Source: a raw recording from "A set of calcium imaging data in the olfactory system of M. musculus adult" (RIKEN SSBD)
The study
In vivo two-photon GCaMP imaging of sensory neurons, their axon terminals in glomeruli, and mitral/tufted (M/T) cells in the mouse. The collection compares activity during different nasal airflows (natural breathing, artificial sniffing, continuous flow) and during odors at several dilutions.

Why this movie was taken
It is one recording of that series, the periodic-airflow condition with benzaldehyde 1:100000; a continuous-airflow counterpart exists. Odor, dilution, airflow (one artificial sniff per 0.6 s) and cell type (M/T dendrites in glomeruli) are inferred from labels or signals. GCaMP variant not recorded. Both panels show the same 509 x 24 µm strip, 0.66 µm per displayed pixel. Top, gray: fluorescence (brighter with more calcium), fixed contrast, lightly smoothed. Bottom: dF/F against the 41-46 s mean, 4 µm blur: black no change, red +30%, yellow +80%, white +150% or more, blue -25%, cyan -50%. 188 frames, 0.106 s apart, each the mean of 3 scans, cover 41.0-60.8 s of a 315 s recording. Stimulus times are not recorded; the first of six odor presentations is inferred at about 48 s from sampled trials. No motion or bleaching correction, so shifts may mimic signal changes.

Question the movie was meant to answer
Does M/T fluorescence change with the periodic airflow or around the inferred odor time and, if so, where, when and in which direction?

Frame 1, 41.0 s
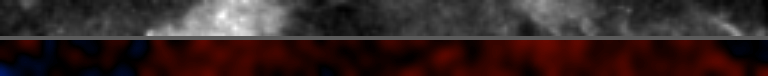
The strip crosses the glomerular layer of the mouse olfactory bulb, where the axons of sensory neurons sharing one odorant receptor converge on a glomerulus and release glutamate onto the tufted apical dendrites of mitral and tufted (M/T) cells. Periglomerular and short-axon cells restrain this input, and granule cells inhibit the M/T lateral dendrites deeper down, so an odor can either excite or suppress a given glomerulus. In other work, sensory neurons also respond to airflow itself, at least partly through mechanosensitivity (PMC7378796), so each inhalation can pace the bulb even without odor. Here artificial sniffs arrive every 0.6 s, about six frames per cycle, and dilute benzaldehyde is expected near 48 s, testing how airflow rhythm and odor combine.

For now the M/T dendrites are in their pre-odor state. One tuft has the strongest GCaMP fluorescence; it widens from about 60 to 90 µm across the strip, a plausible section through one glomerulus, since mouse glomeruli have a median effective diameter near 78 µm (PMC12686850). A dimmer tuft lies farther along, and a thin process, probably a dendrite, near the far end. Brightness alone may reflect expression or dendrite density rather than activity. Most of the strip sits slightly above its baseline mean, with patches at one end slightly below. This may be one phase of sniff-locked calcium, but a single frame cannot separate that from noise, tissue movement or bleaching.

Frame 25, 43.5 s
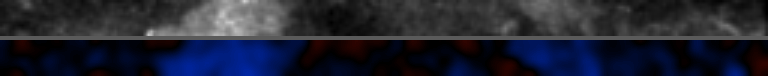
The M/T dendrites of the brightest tuft are cycling between higher and lower calcium before any odor is expected. Their GCaMP signal peaks about 20% above baseline at 41.4, 42.1, 42.7 and 43.2 s and falls about 20% below it between peaks, as at 41.8 and 43.0 s; by 43.5 s it is falling again. The peaks keep to the 0.6 s sniff, and the rhythm is missing when apparently the same region is recorded under continuous airflow, so pulsed airflow drives it, with sensory axons probably releasing glutamate once per inhalation and calcium clearing between.

The second tuft follows with about half the swing. The neuropil between them swings less still and runs about 0.1 s late, dipping at 41.4 s and rising at 42.3 s. Such differences in timing argue against a uniform brightness flicker. Pulsed air could also shift the focus, but the strip does not slide with the sniff, and a small bright structure at the main tuft's edge brightens and dims far less than the tuft. The swings return to baseline, giving no sign of a lasting change.

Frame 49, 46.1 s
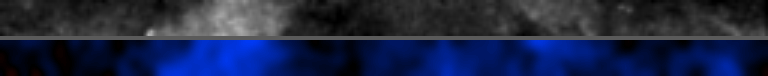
The M/T dendrites of the main tuft are still cycling in calcium around an unchanged average, so the pre-odor rhythm holds. Their GCaMP signal is 15 to 20% above baseline at 44.4 and 45.7 s and about 20% below it at 44.8 and 46.1 s. On the 0.6 s sniff, these points again fall onto one cycle: 44.4 s repeats the high phase seen at 41.4 s, and 44.8 s the low phase of 41.8 s. This strengthens the case for airflow pacing, probably through one burst of sensory input per sniff.

The neuropil between the tufts is raised at 44.0 and 45.2 s but slightly low at 44.4 s, when the main tuft is high. It lags by about 0.1 s, cycle after cycle, perhaps because its inputs or local inhibition differ. The second tuft swings less and lags only about 0.03 s. The thin dendrite also fades at 44.8 and 46.1 s; being M/T dendrite itself, it may be showing its own sniff-locked calcium as readily as a focus change.

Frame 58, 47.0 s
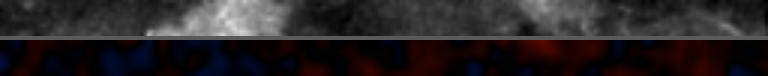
The main tuft's M/T dendrites now pass through one full calcium cycle that can be followed step by step, still at the airflow's pace and before the inferred odor. GCaMP climbs from about 20% below baseline at 46.1 s to nearly 15% above at 46.3 s, is near baseline at 46.4 s, bottoms out about 20% below at 46.6 s, and peaks again at 46.8 s. This next peak comes one sniff after 46.3 s, within the frame spacing, which fits one volley of sensory glutamate per sniff, probably followed by calcium clearance and local inhibition.

The neuropil between the tufts peaks at 46.4 s and stays slightly raised at 46.5 s, when the main tuft is already low, so its lag of about 0.1 s holds. The second tuft and thin dendrite roughly follow the main tuft. The fall takes 0.3 s, quick for GCaMP, so a sniff-locked focus change may add to it, although no sideways movement accompanies it. By 47.0 s all are near baseline, with no sign of an odor response.

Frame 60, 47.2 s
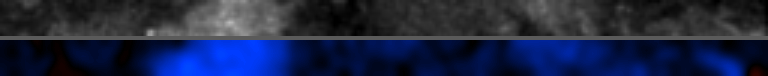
The main tuft's M/T dendrites drop into the low-calcium phase of another airflow cycle. Their GCaMP signal goes from near baseline at 47.0 s to about 15% below at 47.1 s and a little over 20% below at 47.2 s. This comes 0.6 s after the low at 46.6 s, so it fits the pause between sensory volleys, probably with calcium clearing and local inhibition. The trough is no deeper than earlier ones such as that at 41.8 s, so nothing here suggests odor suppression; a missing rise near 47.5 s would be better evidence.

The second tuft goes from slightly raised to moderately low, and the neuropil between the tufts from slightly raised to slightly low. Both fall after the main tuft, as in earlier cycles. The main tuft's outline stays in place, arguing against a sideways shift. The thin dendrite fades too, which may be its own sniff-locked calcium or a small focus change.

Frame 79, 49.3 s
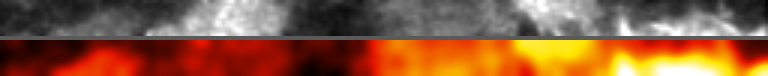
The M/T dendrites now show their first clear odor-like response, a strong calcium rise added to the airflow rhythm in some glomeruli but not others. Through 48.9 s the main tuft only cycles, 15 to 20% up at 47.5, 48.0 and 48.6 s and low at 47.9 and 48.9 s. Its return near 47.5 s rules out lasting suppression at 47.2 s.

The response starts at 49.2 s in the far-end dendrites and second tuft, already 30 to 40% up while the region between the tufts is still at baseline. One frame later, at 49.3 s, GCaMP reaches about 150% above baseline in the brightest far-end dendrites, 70 to 80% in the second tuft and 50% in the region between. A dim patch on the main tuft's other side gains 20 to 30%. The main tuft is about 20% up, no more than a sniff peak.

Benzaldehyde probably activated receptors feeding these regions, with sensory glutamate driving their tufts; the lag after 48 s could be delivery delay. The far end and the region between the tufts also respond strongly, and the second tuft more weakly, at 48.8 to 49.0 s under continuous airflow, so the rise does not need a sniff. The sharp edge and roughly 90 µm width of the "neuropil" suggest it is itself a glomerulus, dim at rest. Such selectivity argues against movement alone.

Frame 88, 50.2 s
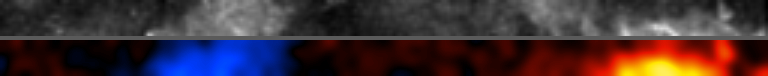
The odor response now splits into different time courses, so benzaldehyde is not simply scaling up one shared sniff rhythm. In the region between the tufts, probably a glomerulus, M/T calcium peaks at 49.5 s, about double its baseline, then falls to about 20% above by 49.9 s. At 50.1 s, the same point in the next sniff, it barely rises: one late, brief transient. Receptor adaptation, weaker odor or local GABA release onto the tuft could each end it; presynaptic inhibition is less likely, since other work suggests it sets the gain rather than the timing of sensory glutamate release (PMC8059884).

The second tuft peaks at 49.4 and again, more weakly, at 49.9 s. The far-end dendrites also surge twice, at 49.4 and 50.0 s, but stay roughly 80% above baseline between surges, probably because their input is stronger or clearance is incomplete. The 0.6 s spacing suggests one surge per sniff, but under continuous airflow the far end surges twice with the same spacing, at 49.0 and 49.6 s. Pulsed odor delivery could therefore set the pair, and sniff pacing of the surges is not established.

The main tuft keeps cycling, about 20% up at 49.8 s and 20% down at 50.2 s, no deeper than before odor. Neighbours moving in opposite directions argue against a focus shift as the main cause.

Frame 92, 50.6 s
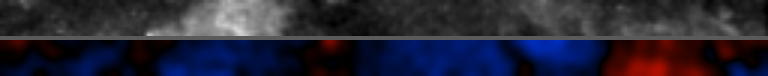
The responding M/T dendrites now lose their odor-driven calcium, and the glomeruli dip below what the sniff rhythm alone predicts. GCaMP in the brightest far-end dendrites falls from nearly 100% above baseline at 50.2 s to under 50% at 50.4 s and about 20% at 50.6 s, with no third surge near 50.5 s. A smooth fall over 0.4 s fits calcium clearance with little new glutamate. Odor offset, receptor adaptation or inhibition could each explain it; without stimulus times they cannot be separated.

The second tuft also misses its expected sniff peak and slips to about 10% below baseline by 50.6 s. Its neighbour between the tufts is about 9% low at 50.6 s, when its own sniff rhythm should be bringing it to a peak, so both run 12 to 14% below the pre-odor cycle. This may be inhibition following excitation or a brief loss of sensory drive.

The main tuft recovers from 20% below baseline to 12% above at 50.4 s, a slightly lower peak than before, then dips again. Its continued cycling suggests airflow drive persists, so the lost surges are local.

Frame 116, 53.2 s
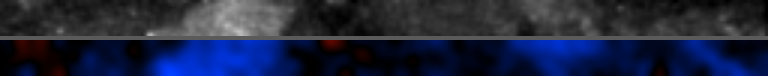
The odor-driven calcium has cleared and the M/T dendrites are back to the airflow rhythm, at first around a slightly lowered average. The far-end dendrites, about 20% above baseline at 50.6 s, are near it by 51.1 s and do not surge again. Odor-evoked glutamate release there has probably ended, through odor offset or adaptation.

The main tuft keeps its timing and nearly its full swing, but its peaks reach only 9 to 12% at 51.1, 51.7 and 52.2 s, against 15 to 20% before odor, while its troughs stay 20 to 25% down. Its peak is back to 17% at 52.9 s. Its average thus sits about 5% low for some 2 s, so airflow drive passed through the odor period with its rhythm unchanged but its level briefly reduced. Between the tufts, calcium averages about 6% below its pre-odor cycle around 51.3 s and recovers most of this by 52.9 s; the second tuft does much the same.

Shallow, recovering lows in all three glomeruli could come from spreading inhibition, slightly weaker sensory drive or an odor aftereffect on ongoing release. A shift of 0.1 to 0.2 µm in the tissue image appears near 50 s, but it persists, so it explains a lasting offset better than this recovering one.

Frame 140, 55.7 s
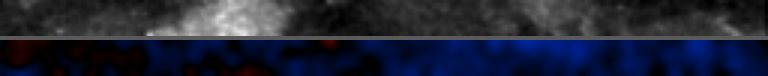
The M/T dendrites carry on with airflow-paced calcium cycling, and no second odor response appears. The main tuft's GCaMP is about 15% up at 54.0 and 55.3 s, about 20% down at 53.2 and 54.4 s, and in between at 53.6, 54.9 and 55.7 s. Folded on the 0.6 s sniff, these form one cycle matching the pre-odor timing, with nearly the same swing. The second tuft peaks with it at under 10%, while the far-end dendrites stay near baseline and do not repeat their odor surges.

The glomerulus between the tufts is slightly raised at 53.6 and 54.9 s but not at 54.0 or 55.3 s. It still lags the main tuft by about 0.1 s, as it did before odor, probably reflecting slower input or different inhibition, so the odor did not reset its timing. All the M/T regions average 2 to 3% below their pre-odor level, small enough to be bleaching or slow drift. The thin dendrite still follows the main tuft, so a sniff-locked focus change remains possible.

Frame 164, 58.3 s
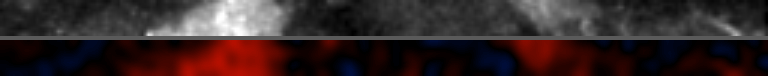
The M/T dendrites remain in the airflow-paced state, with no new odor response. The main tuft's GCaMP is 17% below baseline at 56.1 s, slightly raised at 56.6 s and about 18% up at 57.0 s. It is just over 20% below at 57.4 s, slightly low at 57.8 s and again about 18% up at 58.3 s. Folded on the 0.6 s sniff, these again form one cycle. Its swing is within a few percent of the pre-odor one and its timing is unchanged, so the odor left no visible lasting change in the rhythm.

The second tuft follows with smaller swings, and the far-end dendrites do not repeat their odor surge. The glomerulus between the tufts is about 5% low at 57.0 s, when the main tuft peaks, but near baseline at 56.1 s, close to the main tuft's trough, supporting its lag of about 0.1 s.

The thin dendrite still fades in the 57.4 s trough, through its own calcium or a small sniff-locked focus change.

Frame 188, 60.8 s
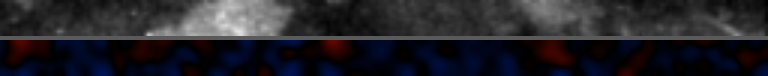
The M/T dendrites end the movie still following the airflow, with no second odor response. The main tuft's GCaMP peaks 13% above baseline at 58.8 s, 15% at 59.4 s, 12% at 60.1 s and 16% at 60.6 s, with troughs just over 20% below at 59.2 and 60.4 s, and is near baseline at 60.8 s. The 0.6 s cycle therefore keeps its full swing to the end, with no fading of the peaks that would suggest weakening sensory drive. Its average is a few percent below the pre-odor level, as it is in the other M/T regions, which bleaching or slow drift could explain.

The glomerulus between the tufts is lowest, about 10% down, at 58.7 and 59.9 s, just after the main tuft's troughs, again supporting its lag. The far-end dendrites do not surge. The thin dendrite dims at 60.4 s with the main tuft.

Overall, airflow paced the main tuft throughout, while the presumed odor briefly excited the neighbouring glomeruli from about 49.2 s, and a shallow sag of about 2 s followed.

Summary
Sensory axons sharing one odorant receptor converge on a glomerulus and excite M/T dendrites, while local inhibitory cells shape the response. Each artificial sniff can also drive this input without odor. From 41.0 s the main tuft's GCaMP signal cycled from about 20% above to 20% below its baseline mean every 0.60 s, probably reflecting one sensory volley per sniff. The second tuft swung about half as much, and the region between the tufts, probably a glomerulus, swung less and lagged by 0.1 s.

At 49.2 s the presumed odor began to raise calcium in the far-end dendrites and second tuft. By 49.3 to 49.4 s the brightest far-end dendrites were about 150% up and the second tuft 80%. The region between them started one frame later, peaked near 110% at 49.5 s and was mostly back by 49.9 s. The far-end dendrites surged again at 50.0 s and were near baseline by 51.1 s. The main tuft kept cycling, but from 50.4 to about 52.5 s its average, and that of its neighbours, sagged by roughly 5%. From 53 to 60.8 s the airflow rhythm continued at nearly its original swing, 2 to 4% below the earlier mean.

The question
Yes for airflow, probably for odor. M/T fluorescence rises and falls at the sniff period before, during and after the presumed odor, most strongly in the main tuft, and this rhythm is missing in the continuous-airflow recording. Around the inferred odor time, calcium increases from 49.2 to about 50.6 s in the far-end dendrites, second tuft and region between them, but hardly beyond sniff peaks in the main tuft. Similar regions respond at about 48.8 to 50 s under continuous airflow, which supports odor over a chance event. At 50.2 s the far end is high while the main tuft is low, which argues against movement as the main cause. A small decrease follows for about 2 s; no lasting suppression can be told apart from bleaching or drift. Without stimulus times, these presentations cannot prove that benzaldehyde caused the rise. The tissue moves sideways by less than 0.05 µm with the sniff and a bright structure at the main tuft's edge varies little, so movement is a minor contributor, though a change in depth is not fully excluded.

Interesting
1. The main tuft follows airflow most strongly yet gains almost nothing extra from the odor, while the far-end dendrites do the reverse. Under continuous airflow the main tuft shows two small rises of about 15% at the odor time, so it may respond weakly. Airflow and odor sensitivity may depend on receptor type. I am fairly sure of the pattern, less of the cause. Compare odor panels and blank trials, and image the sensory axons.

2. The region between the tufts fires one large transient, whereas the far-end dendrites surge twice, 0.6 s apart. The same contrast appears under continuous airflow, where the region between the tufts adds only a small second rise, so the surges need not be set by sniffs; pulsed odor delivery is an alternative. Receptor adaptation or inhibition onto the tuft could shorten the first. I am confident of the difference. Record odor concentration at the nose, check the other five presentations, then image glutamate release and block GABA receptors.

3. That region lags the main tuft by a steady 0.10 to 0.13 s within the sniff, both before and after odor, and also starts its odor response one frame late. Slower input or different inhibition could stagger glomerular output in this way. My confidence in the lag is high and in its cause low. Measure it against recorded airflow, with a calcium-insensitive marker, and image the sensory axons to see whether they already lag.

